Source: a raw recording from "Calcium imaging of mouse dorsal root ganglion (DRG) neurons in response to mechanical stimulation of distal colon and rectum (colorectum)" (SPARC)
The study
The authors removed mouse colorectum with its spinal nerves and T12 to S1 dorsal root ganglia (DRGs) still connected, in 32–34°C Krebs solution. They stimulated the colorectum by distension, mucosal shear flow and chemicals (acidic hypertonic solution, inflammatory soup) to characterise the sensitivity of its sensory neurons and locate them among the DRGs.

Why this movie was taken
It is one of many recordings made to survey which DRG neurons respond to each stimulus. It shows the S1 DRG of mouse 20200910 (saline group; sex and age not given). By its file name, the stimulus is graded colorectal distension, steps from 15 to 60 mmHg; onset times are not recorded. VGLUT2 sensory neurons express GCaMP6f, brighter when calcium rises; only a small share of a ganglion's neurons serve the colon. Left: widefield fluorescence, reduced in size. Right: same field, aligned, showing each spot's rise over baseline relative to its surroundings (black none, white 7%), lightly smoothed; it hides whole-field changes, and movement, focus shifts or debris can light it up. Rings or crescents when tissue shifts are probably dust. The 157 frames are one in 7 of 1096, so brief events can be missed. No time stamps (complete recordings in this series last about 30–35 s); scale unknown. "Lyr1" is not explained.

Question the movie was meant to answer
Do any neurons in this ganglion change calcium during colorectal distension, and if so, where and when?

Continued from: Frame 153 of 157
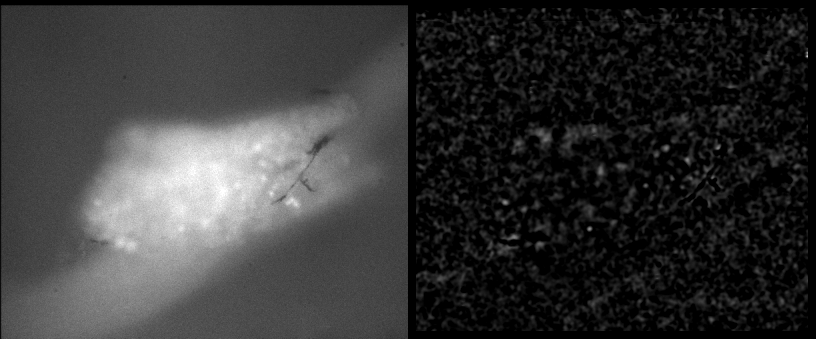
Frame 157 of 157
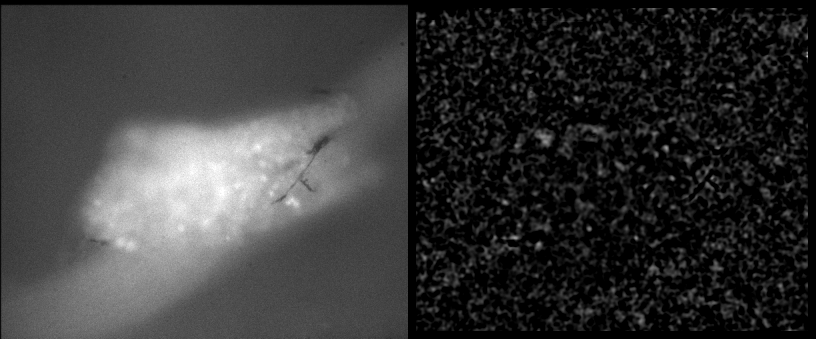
The sensory neurons end the recording, over probably the last 0.8 s, without a convincing calcium rise, and the ganglion stays steady near its starting position with no new pull. The mid-ganglion spot weakens only a little and remains above its early level, with the second faint spot still beside it. The last frame is grainier than the rest, which makes both harder to see. The upper-margin patch and edge band persist, as do the faint spots near the lower margin and tapering end.

Across the movie, most apparent rises came and went with the ganglion's position, debris and tissue edges. The mid-ganglion spot is the exception, since it rose as the third pull ended and was present in every rest after that. It may be a neuron with raised calcium, but it did not brighten visibly with the onset of any pull. This recording therefore gives no clear evidence that visible S1 neurons responded to distension. Colon afferents may be few here or lie deeper, and weak or brief firing could be hidden by blur, movement or skipped frames, so it does not show that S1 lacks distension-sensitive neurons.

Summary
S1 sensory neurons can carry colorectal stretch signals toward the spinal cord. Spikes that invade their somata admit calcium, which brightens GCaMP6f. Here the ganglion was pulled repeatedly, but no neuron showed a clear calcium rise tied to a pull. Times below are estimates, assuming about 0.2 s per frame.

The ganglion made four excursions from its starting position, leaving at frames 8, 40, 73 and 105, about 6.5 s apart. Each hold lasted nearly 5 s, and each was larger than the last, at about 4, 5, 6 and 8% of the image height. The first three rests lasted about 1.5 s, and the last ran from about frame 130 to the end. During excursions many somata blurred and debris lit up. On return, soma-sized spots and the upper-margin patch reappeared together.

These were probably the four distension steps, felt through the attached nerve. A closely similar preparation used 15, 30, 45 and 60 mmHg for 5 s each (PMC6513768). A second distension recording of this ganglion, which looks focused at another depth, shifts at the same times after its start and in the same growing order. Contractions would not keep such time. No pressure trace proves it.

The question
The movie answers this only partly. I see no convincing distension response at any place or time. Spots are present in the rests (frames 1 and 150) but weak or absent in the excursions, so they dim when distension probably acts. Debris and edges brighten in step with excursion size (frames 20, 50, 85 and 115).

One mid-ganglion spot is not explained by position alone. It rises at frames 97–99, as the third pull ends, by about 2% over its surroundings. It is absent or weak at the same offsets earlier, and it returns in the last rest (131–157). It may be a neuron with raised calcium, but a tilt or change of depth remains possible, it does not rise at any onset, and the second recording shows no matching change there.

A rise of about 5% in a single soma should have stood out, but most rises of 3% or less would have been missed, and blur is worst during the pulls. The movie does not show that S1 lacks colon afferents. In the similar preparation 8.3% of 791 colorectal afferents were in S1, and most of those responded to distension (PMC6513768).

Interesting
1. The ganglion may act as an unintended pressure gauge. Its excursions grow with every step and it creeps back slowly after each, as stretched viscoelastic tissue would. I am confident of the growth and timing, less so of the cause. Synchronised pressure and displacement traces, with the nerve anchored or the colon left undistended, would test this.

2. The mid-ganglion spot might be an afferent excited late in, or after, the third step, or a neuron unrelated to the colon. Confidence is low. Repeating the series with continuous focus correction, and asking whether the same cell brightens each time, would separate these.

3. The pulls excite no obvious group of neurons, so somata and axons may tolerate modest tugging, leaving stretch detection mainly to the endings. Confidence is low, because blur could hide firing and nerve strain is unknown. Controlled nerve pulls with electrical recording would help.

